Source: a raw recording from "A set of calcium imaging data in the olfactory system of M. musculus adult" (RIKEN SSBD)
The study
In vivo two-photon GCaMP imaging of sensory neurons, their axon terminals in olfactory bulb glomeruli, and mitral/tufted cells, comparing activity during nasal airflow and during odors at several dilutions.

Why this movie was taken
It is one trial of a concentration series in one area of one living, tracheotomized mouse; the series includes acetophenone and guaiacol mixtures at several dilutions and a blank. Here the odor is a mixture containing acetophenone, 1:300 (inferred from the file label; proportions unknown). The indicator is GCaMP3 in mitral/tufted cells, probably their dendrites in glomeruli (inferred). Artificial sniffing, one cycle per 0.6 s (inferred). Stimulus times were not recorded; odor onset is put at about 55 s by inference from other trials, and its end is unknown. Both panels show the same 509 x 24 µm strip. Top: fluorescence (gray). Bottom: dF/F against the mean of 48-53 s: black no change, red +30%, yellow +80%, white +150% or more, blue -25%, cyan -50%. 207 frames, 0.106 s apart, each the mean of 3 scans, cover 48.0-69.8 s of a 73 s recording. Spatially smoothed; no motion or bleaching correction; detector offset not subtracted.

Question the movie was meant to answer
Does mitral/tufted cell fluorescence change during this odor trial, and if so where along the strip, when, in which direction and with what time course?

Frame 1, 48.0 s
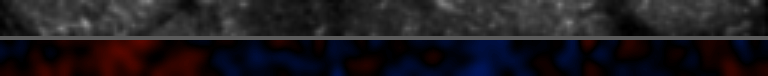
Mitral and tufted cells are the output neurons of the olfactory bulb. Each typically sends its apical dendrite into one glomerulus, where axons of sensory neurons sharing one odorant receptor release glutamate onto it. Depolarization and spiking let calcium into the dendritic tuft, and GCaMP3 brightens; periglomerular and granule cells supply inhibition that can lower the signal. In this strip, patches of mottled fluorescence separated by dim gaps are probably tufts of several glomeruli, with the gaps being borders populated by unlabelled cells, or vessels.

The tracheotomy separates nasal airflow from breathing, so artificial sniffs set when odor reaches the epithelium. Airflow itself can drive sensory neurons, so the baseline is not necessarily silent. The trial asks which glomeruli the acetophenone mixture excites or suppresses beyond that background, and how quickly.

About 7 s before the inferred odor onset, the cells are in this ongoing state. Calcium signal is slightly above its pre-odor mean, by about 5% and nowhere more than about 10%, across the tufts near one end, and a few percent below it in patches around the middle. This could be spontaneous or sniff-locked activity, but noise or slight tissue movement could look the same, and a single frame cannot separate them.

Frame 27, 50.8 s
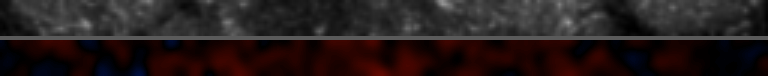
The mitral/tufted cells are still in their pre-odor state, and their calcium rises and falls with every presumed sniff. Broad highs come at about 48.4, 49.1, 49.6, 50.2 and 50.8 s, with lows between them, so the swing already repeats every 0.6 s. It is small, about 5% either side of the mean in most tufts. The near-end tufts reach about 10% at 48.4 and 49.1 s, and no spot exceeds about 20%.

Airflow-driven input from mechanosensitive sensory neurons, shared by many glomeruli, is a plausible cause: in rats with artificial nasal airflow, some mitral/tufted cells adopt the airflow rhythm [PMC3027679]. Slight axial movement at the same rate could contribute. The resting tuft pattern is unchanged, and no glomerulus has settled at a new level. An odor response must therefore outlast one sniff or rise far above this few-percent swing.

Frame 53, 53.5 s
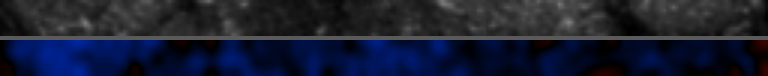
The mitral/tufted cells are still following the presumed sniff before odor, with highs at about 51.4, 52.0, 52.6 and 53.2 s and lows midway between. Each swing is about 5% either side of the mean. The high at 52.6 s is the largest, about 10% in some tufts past the middle, and the low at 53.5 s is deepest, about 10%, in the tufts near one end. Because every 0.6 s cycle carries one rise and one fall, airflow-driven input shared by many glomeruli is the simplest explanation. The strip shows no sideways shift at this rate, though a small axial one cannot be excluded.

At 53.1 s, a stretch about a third of the way along averages about 5% above the mean, with one bright process near its edge reaching about 20%, while most neighbors are still rising out of their low. It had already led the others in this way at 49.5 s, so this is probably its own sniff-locked rise coming slightly early rather than an isolated burst. Nothing is sustained, and the tuft pattern is unchanged.

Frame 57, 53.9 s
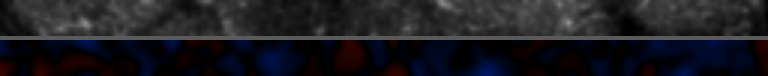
The mitral/tufted cells are still in their pre-odor state and complete one more sniff-locked swing with no lasting rise or fall. The low of 53.5 s reverses within about 0.3 s. Signal recovers first in tufts around a third of the way along, while the end with the deepest low stays below the mean until 53.6 s. By 53.8 s most tufts are a few percent above the mean, and by 53.9 s they are back near it.

This high falls on the same 0.6 s rhythm as those before. GCaMP3 can follow it: its transients in cultured heart muscle cells decayed in roughly 0.2 s [PMC4630588], so a swing of a few percent per sniff does not need a focus shift to explain it. The stretch a third of the way along tends to peak about 0.05 s before its neighbors, as expected if glomeruli receive airflow-driven input at slightly different times. No glomerulus stands apart in a sustained way.

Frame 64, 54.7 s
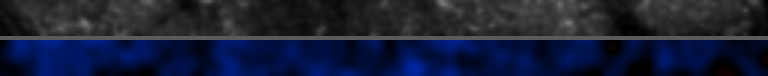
The mitral/tufted cells have still not settled at a new calcium level just before the inferred odor onset. Signal is about 5-8% low along most of the strip at 54.1 s, rises to a few percent above the mean, mainly across the central tufts, at 54.4 s, then falls to about 5-9% low by 54.7 s.

The lows at 53.5, 54.1 and 54.7 s continue the 0.6 s presumed sniff rhythm present from the start. Rhythmic airflow input, or inhibition following it, probably causes it. The swing is proportionally larger in the dim tufts a third of the way along than in the brightest tufts past the middle, and is weakest in the wide dark gap, which fits neural activity better than a whole-field change in focus, although a small axial shift cannot be excluded. The widespread, reversible low at 54.7 s is therefore not evidence of odor suppression.

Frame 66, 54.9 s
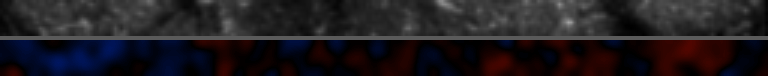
The mitral/tufted cells come out of the low phase of the sniff unevenly, right at the inferred odor onset. Signal is still about 3-8% below the mean in most tufts at 54.8 s, although the glomerulus beyond the widest dark gap is already back at it. By 54.9 s that glomerulus is about 5% above the mean and the tufts before the gap about 2%, while tufts at the opposite end remain about 5% below.

The rebound comes 0.6 s after the previous high, so it fits the presumed sniff rhythm and needs no odor to explain it. The glomerulus beyond the gap also leads slightly in the blank and in other trials of this area, so the stagger is probably a stable difference in when airflow drives or inhibits each glomerulus, rather than a chance tilt of the tissue. The rise is no larger than earlier baseline swings, so only its persistence or growth in particular glomeruli through the next sniffs would point to an odor response.

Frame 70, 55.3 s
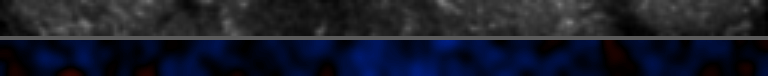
The mitral/tufted cells complete another brief sniff-locked rise and fall, with no sign yet of an odor response. The rise that began in the glomerulus beyond the wide gap and its neighbors reaches most tufts by 55.0 s, at about 3-6% above the mean, and the lagging end just reaches it. It breaks into a patchwork by 55.1 s. By 55.3 s nearly all tufts are about 3-7% below the mean, and the glomerulus that rose early has not held its gain.

This low follows those at 53.5, 54.1 and 54.7 s by another 0.6 s, as expected of airflow-driven input followed by decay or inhibition. Because the low repeats the pre-odor pattern, it is not evidence of odor suppression. Odor may not yet have reached the epithelium, or its onset may be later than inferred.

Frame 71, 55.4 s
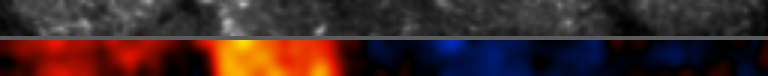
Mitral/tufted cells of probably one glomerulus, about a third of the way along the strip, are now strongly excited, the first candidate odor response. Their calcium signal jumps within about 0.1 s from near or slightly below the mean to roughly 35-65% above it. The rise fills a sharply bounded stretch about 80 µm wide, a plausible width for one glomerulus, as expected if many tufts share excitation from sensory axons expressing one receptor. Tufts from the middle onward stay near or slightly below the mean.

This selectivity and size, several times the largest baseline swing, argue against focus shifts, and the abrupt start suggests synchronous input, probably the first odor-bearing sniff.

Tufts toward the near end also rise, by about 10-25%, but this need not be odor: in the blank trial the same tufts rise by about 50% for one sniff at about the same time, while the glomerulus excited here barely changes. A change in airflow when the odor valve switches could drive them. The slight lows elsewhere match the baseline and do not show lateral inhibition.

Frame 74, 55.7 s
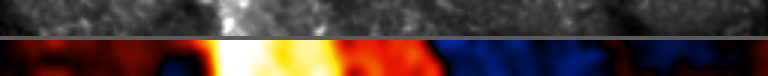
The odor response is now clear, and a second glomerulus has probably joined. Calcium in the first responding tufts climbs from roughly 35-65% above the mean to about 100% or more by 55.5 s, passes 150% at their near-end side by 55.6 s, then levels off. The border stays fixed and the tuft texture brightens in place, so shared sensory-axon excitation fits far better than movement, and the size is more than ten times the baseline swings.

The adjoining tufts, a stretch of about 65 µm with its own sharp edge, start about 0.1 s later and hold at roughly 30-45%. Weaker or later receptor activation, or stronger inhibition, could explain this. Near-end tufts peak near 25% at 55.5 s and fade to about 5-15%, a one-sniff transient like the one they show in the blank trial.

Beyond the middle, most tufts remain about 5-10% below the mean, without the rebound expected around 55.6 s from the earlier rhythm. Odor-evoked inhibition becomes possible, but one missed rebound is weak evidence.

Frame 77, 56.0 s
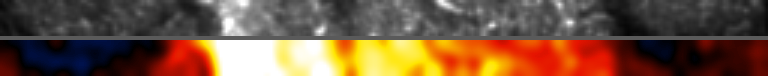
The odor response now spreads to more glomeruli, in a step that probably marks the second odor-bearing sniff. Mitral/tufted cells past the middle, up to the wide gap, stay about 5-15% below the mean until 55.8 s, turn weakly positive at 55.9 s and reach roughly 30-60% by 56.0 s. Their processes brighten in place and the rise stops at the gap, supporting excitation over focus shift. This stretch, about 120 µm wide, could hold one or two glomeruli.

The second responding tufts step up simultaneously, from 30-45% to about 60-100%, roughly 0.5 s after the first jump, near one presumed sniff cycle. Weaker receptor input may need another sniff to recruit these cells, or early inhibition may have delayed them. The low I considered possible inhibition was therefore not lasting suppression.

The first tufts stay strongly active, with more exceeding 150%. Tufts beside their near-end border rise by about 20-30%, while those farther out dip slightly and those beyond the gap stay near baseline.

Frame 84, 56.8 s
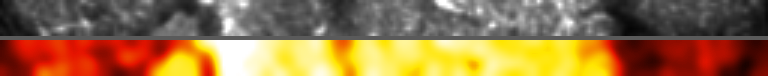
The mitral/tufted cells past the middle are driven up another step, probably by a third odor-bearing sniff. Their calcium peaks near 50-65% above the mean at 56.2 s, sags to about 35-45% by 56.5 s, then climbs to roughly 80-100% by 56.7 s. This begins about 0.6 s after the previous step, supporting sniff-by-sniff recruitment, with incomplete GCaMP3 decay between sniffs helping responses add up. The second tufts follow the same pulse, dipping to about 80% and returning to about 105%.

The first glomerulus is past its peak: it falls from about 140% to 105% by 56.8 s, with less of its near-end side exceeding 150%. Receptor adaptation, transmitter depletion or growing inhibition could limit it.

A smooth, wedge-shaped area about 30 µm wide beside its near-end border sags at 56.5 s, then reaches roughly 70-90%. It is larger than a tufted cell body, usually 10-20 µm [PMC11881907], and is cut off by the strip, so it is more likely the edge of another glomerulus. Farther near-end tufts pulse to about 20% at 56.4 s and 30% at 56.8 s, now above their baseline swings. Tufts beyond the gap also rise weakly, to about 15-20%.

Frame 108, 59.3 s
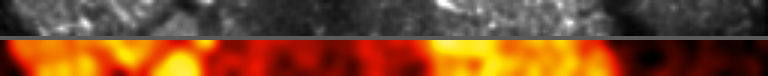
The glomeruli now part ways: the earliest, strongest responder shuts down while others stay active. Mitral/tufted cells of the first glomerulus hold above 100% until 57.3 s, then decline sniff by sniff, peaking near 100% at 57.8 s, 75% at 58.4 s and 40% at 58.9 s and reaching about 20% by 59.3 s. The second tufts follow a little later, with peaks falling from about 95% at 57.9 s to 55% at 59.0 s. Cells past the middle keep pulsing on every sniff between roughly 60-70% and 90-105%.

Odor ending alone would not easily explain this, because near-end tufts build up over successive sniffs to about 55%, a late response. Strongly driven sensory neurons may adapt or enter depolarization block soonest, or presynaptic inhibition may cut their transmitter release; slower odor clearance at some receptors remains possible. In a 1:100 trial of the same mixture the same two glomeruli fall silent more than a second earlier, as expected if stronger drive ends the response sooner.

Cells beyond the gap, which pulsed weakly to about 20% at 57.0-57.4 s, fade back to baseline.

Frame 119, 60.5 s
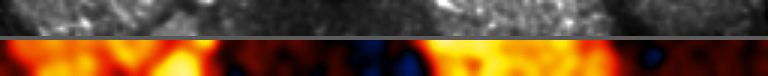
The glomeruli complete their split: mitral/tufted cells in the two early responders fall silent while their neighbors stay excited. The first and second responding tufts slide from roughly 20-30% above the mean to about 10% by 60.1 s and near baseline by 60.5 s, when patches of the second lie about 5% below it, too little to call suppression. Adaptation of strongly driven sensory neurons or presynaptic inhibition remains the likely cause, since a general loss of odor should also have weakened the others.

The active cells keep pulsing with the presumed sniff, but not together. Tufts past the middle peak near 80-105% at 59.8 and 60.3 s and sag to about 50-65% between. Near-end tufts, swinging between about 30% and 55%, peak about 0.2 s later, at 59.3, 60.0 and 60.6 s. The wedge peaks between the two, closer to the tufts past the middle. The same near-end lag appears in the other odor trials of this area, but before odor and in the blank these regions peak nearly together, so it is an odor-evoked phase shift that tissue movement would not produce. Receptor latency or inhibition could set it; artificial-inhalation imaging elsewhere also finds varied response latencies among mitral and tufted cells [PMC6597857].

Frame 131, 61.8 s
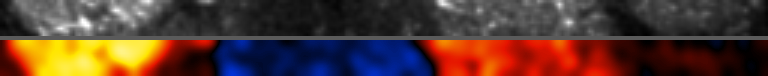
The first responders now fall slightly below their resting calcium, as activity shifts toward the near-end tufts. By 61.8 s mitral/tufted cells of the first and second responding glomeruli lie roughly 5-15% below the mean, within the same sharp borders. Gains nearby argue against bleaching or a general focus shift, but the first glomerulus falls almost as far in the blank trial at this time, so only the second's deepening is likely to be odor-related. Adapted sensory neurons may no longer relay the airflow drive, or periglomerular and granule cells may inhibit these cells.

Cells past the middle peak near 80-105% at 60.9 s and again, lower, at 61.5 s, then decay to about 25-35%. Near-end tufts instead climb from roughly 45% at 61.4 s to 75%, locally about 100%. In the blank trial the near-end tufts alone show one-sniff rises at about 55.4 and 61.4 s, six seconds apart. If these mark valve switching, odor delivery probably ends about now, adding a near-end surge as the past-middle response starts to decay.

The wedge pulses near 110% until 61.0 s, misses its next peak and drops to about 10%, so it is driven separately from the adjacent near-end tufts. Beyond the gap, a brief rise to about 15% at 61.6 s does not last.

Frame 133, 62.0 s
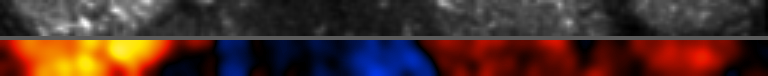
The glomerulus beyond the wide gap may now be joining, just as the cells past the middle fade. Its mitral/tufted cells fall from a brief 15% rise back to about 4% at 61.9 s, then rise within about 0.1 s to roughly 10-25% above the mean, and the rise ends near the glomerulus's edges. That is several times its baseline swings and comes two sniffs after the past-middle cells' last peak but one, so synchronous sensory input on one sniff, or release from inhibition as odor falls, could cause it. An earlier rise here did not last, so its duration is still open.

Tufts past the middle drop from about 25-35% to 10-15%. Their neighbor's opposite change argues against a uniform focus shift, though a tilt remains possible. Near-end tufts stay strongly active, averaging about 55%, lower than at 61.8 s.

Much of the first responding glomerulus returns toward baseline, while the second stays about 10-15% below it. Their low states may therefore be separately controlled, or modulated by the sniff.

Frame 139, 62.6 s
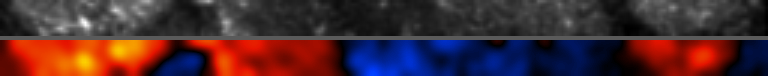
Mitral/tufted cells of the first responding glomerulus suddenly reactivate. They hover around resting calcium until 62.5 s, then jump within about 0.1 s to roughly 20-30% above the mean, up to the same sharp border as their first response. The second tufts stay about 15% below it, so the two are now separately controlled. Falling odor could let adapted or blocked sensory neurons respond again, or inhibition may lift. The rise is twice the largest baseline swing of this glomerulus, so an ordinary airflow-driven pulse is unlikely, though one sniff cannot yet show that it will last.

The glomerulus beyond the gap responds late: it averages about 33% at 62.1-62.2 s, locally up to 45%, sags to about 10%, and recovers to nearly 20% at 62.6 s, consistent with sniff-locked drive. The blank trial shows no such rise. Tufts past the middle finish their decline, slipping about 5-10% below the mean. Near-end tufts remain active but fall from about 60-65% to 40% after 62.3 s, while the wedge lies about 10% below its mean.

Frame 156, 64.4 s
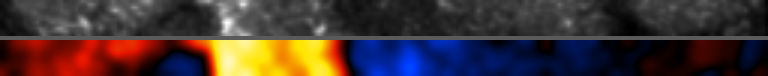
Mitral/tufted cells of the first responding glomerulus are driven into a second strong response, built sniff by sniff. Their calcium peaks at about 30% above the mean at 62.7 s, 50% at 63.4 s, 75% at 63.9 s and nearly 90% at 64.4 s, falling by about a third to a half between peaks. These 0.6 s steps stay inside the original border. Sensory neurons may be recovering from adaptation or depolarization block as odor falls, or inhibition may be lifting; neither is shown here.

The second tufts remain about 15% below the mean, so any recovery is glomerulus-specific. Near-end tufts weaken from about 40% to 20%, with small peaks when the first glomerulus is falling, again showing a later sniff phase.

The late response beyond the gap proves brief: after about 1 s above 10% it decays to sniff-locked pulses of 5-10%. Tufts past the middle stay about 5-10% below the mean, slightly lower than any pre-odor cycle average.

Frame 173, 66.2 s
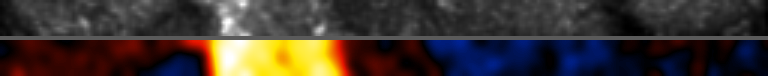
Mitral/tufted cells of the second responding glomerulus are now released from their suppression, also sniff by sniff. Their calcium stays about 15% below the mean until 65.0 s, lifts slightly at 65.2 s, touches the mean at 65.8 s, sags to about 5% below it, and is a few percent above it by 66.2 s. The recovery stops near their original far border, while tufts past the middle remain slightly low, so it is glomerulus-specific. Lifting inhibition or recovering sensory input could cause it. The first glomerulus also returned to baseline before reactivating, but this rise is still within baseline swings.

The first glomerulus pulses with the presumed sniff, with average peaks near 90% at 64.5 s, 97% at 65.1 s and 105% at 65.7 s, and sags to about 50-60% between. Its peaks now grow slowly, so excitation and calcium clearance may be nearing balance. Near-end tufts fade to about 5%, with small rises at 64.7, 65.3 and 65.9 s, about 0.2 s after each peak of the first glomerulus. This fixed lag argues against shared movement as the cause. Beyond the gap, cells stay near baseline.

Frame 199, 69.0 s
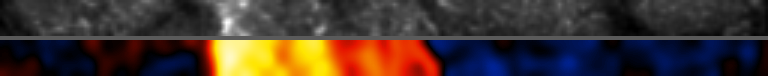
Mitral/tufted cells of the second responding glomerulus move beyond recovery into a second excitatory response. Their calcium is only about 5-15% above the mean at 66.6 s, reaches about 20-25% by 67.2 s and about 33% by 68.0 s, then levels off near 35-40%. The rise fills the stretch between their original borders, so the rise I left within baseline swings was the start of a genuine reactivation.

The first glomerulus keeps pulsing between about 70-85% and 110-117%, its peaks and troughs creeping up only slightly. Near-end tufts finish fading to baseline, and cells past the middle stay about 5-10% below the mean.

Only the two earliest, probably most sensitive, responders are active again, as expected if residual odor is low and their sensory neurons have recovered. However, simple release from depolarization block as odor falls would probably free the most sensitive glomerulus last, and here it returned first. Different recovery times or glomerulus-specific inhibition may explain that order.

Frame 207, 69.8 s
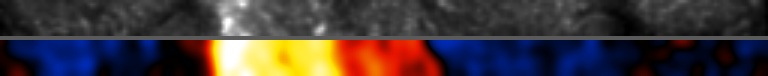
Mitral/tufted cells of the first two responding glomeruli are still active as the movie ends, so this trial does not show when their second response stops. The first glomerulus keeps pulsing: its near-end side exceeds 150% above the mean at 69.3 s, sags by 69.5-69.7 s and rises again at 69.8 s, close to one presumed sniff. Renewed input on each sniff, partly smoothed by GCaMP3's decay, would maintain this plateau. The second holds at about 30-40%, with little sniff modulation and no further growth.

Near-end tufts slip from baseline to about 3-9% below the mean, and cells past the middle stay about 5-10% low. The near-end drop is no larger than in the blank trial, so it may be slow drift or bleaching. The past-middle cells do not sink in the blank, so weak inhibition or lost airflow drive after excitation is possible there, although a small focus change is not excluded. Beyond the gap, cells remain near baseline.

Across the trial, neighboring glomeruli therefore differ in latency, suppression and reactivation. One shared odor time course cannot explain this without differences in receptor sensitivity, adaptation or local inhibition.

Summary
Mitral and tufted cells carry the olfactory bulb's output. Their dendritic tufts gather in glomeruli, where sensory axons sharing a receptor excite them and local interneurons can inhibit them. GCaMP3 reports the resulting calcium.

From 48.0 to 55.3 s the cells swung about 5% either side of the mean on every 0.6 s presumed sniff, probably airflow drive, though slight axial movement is not excluded. At 55.4 s one glomerulus, about a third of the way along, was abruptly excited, passing 150% locally by 55.6 s. Its neighbor followed about 0.1 s later, and tufts past the middle at about 56.0 s, growing stepwise. The first two declined sniff by sniff to baseline by about 60 s and lay 5-15% below the mean at 61.8 s. Tufts past the middle pulsed strongly until about 61.5 s, while near-end tufts built up late and peaked near 61.8 s. The first glomerulus reactivated from 62.6 s and the second from about 66 s. Both were still active at 69.8 s.

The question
Yes, fluorescence changes, clearly and by region. At 54.9 s there is only baseline fluctuation. By 56.8 s excitation fills the first two glomeruli and the tufts past the middle, at roughly 70% to over 150%. At 62.0 s near-end tufts are strongly active, while the second glomerulus is about 10-15% low. At 69.8 s only the first two are excited. Beyond the wide gap, changes were weak and brief but real: sniff-locked pulses of about 15-20% at 56.3-58.1 s and a late rise to about 33% near 62.2 s.

The blank trial supports attributing the large changes to odor. It shows only a one-sniff rise of about 50% in near-end tufts at 55.2-55.6 s, another of about 40% at 61.2-61.6 s, and small sniff-locked pulses, up to about 25%, in the first two glomeruli. The near-end rise at 55.4-55.7 s and part of their surge at 61.6-61.8 s are therefore not clearly odor responses. If the blank's two transients mark valve switching, odor lasted about 6 s, ending near 61 s, but this is inferred. The weak decreases are less secure, since the blank also drifts down by 5-10% in places. Repeats at this dilution were not compared, and unsubtracted offset makes percentages approximate.

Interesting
1. The two earliest responders fell silent during the probable odor period, then reactivated after it. In the 1:100 trial of the same mixture both fell silent more than a second earlier, and only the first had begun to return by the end, near 69.7 s. Sensory adaptation or depolarization block, followed by recovery as odor falls, could explain this. So could inhibition: in awake mice, the more sensitive mitral/tufted glomeruli lose more of their response at high concentration, which that study attributes to inhibitory circuits [PMC11908152, preprint]. I am confident of the sequence, not the cause. Imaging sensory terminals in the same glomeruli, with recorded odor timing and GABA receptor blockade, would help separate these.

2. During odor, near-end tufts peaked about 0.2 s later in each sniff than the tufts past the middle. Before odor and in the blank they peaked nearly together, and the lag recurred in the other odor trials. Odor therefore probably shifts the sniff phase, through receptor latency or inhibition. Confidence is good for the lag, low for the cause. Faster imaging locked to recorded airflow at several sniff rates would test it.

3. The wedge beside the first glomerulus pulsed almost in phase with the tufts past the middle until 61.0 s, then fell while adjacent near-end tufts strengthened. At about 30 µm and cut off by the strip, it is probably the edge of another glomerulus rather than a cell body, though this is a guess. A wider field or a depth stack would show its full outline.

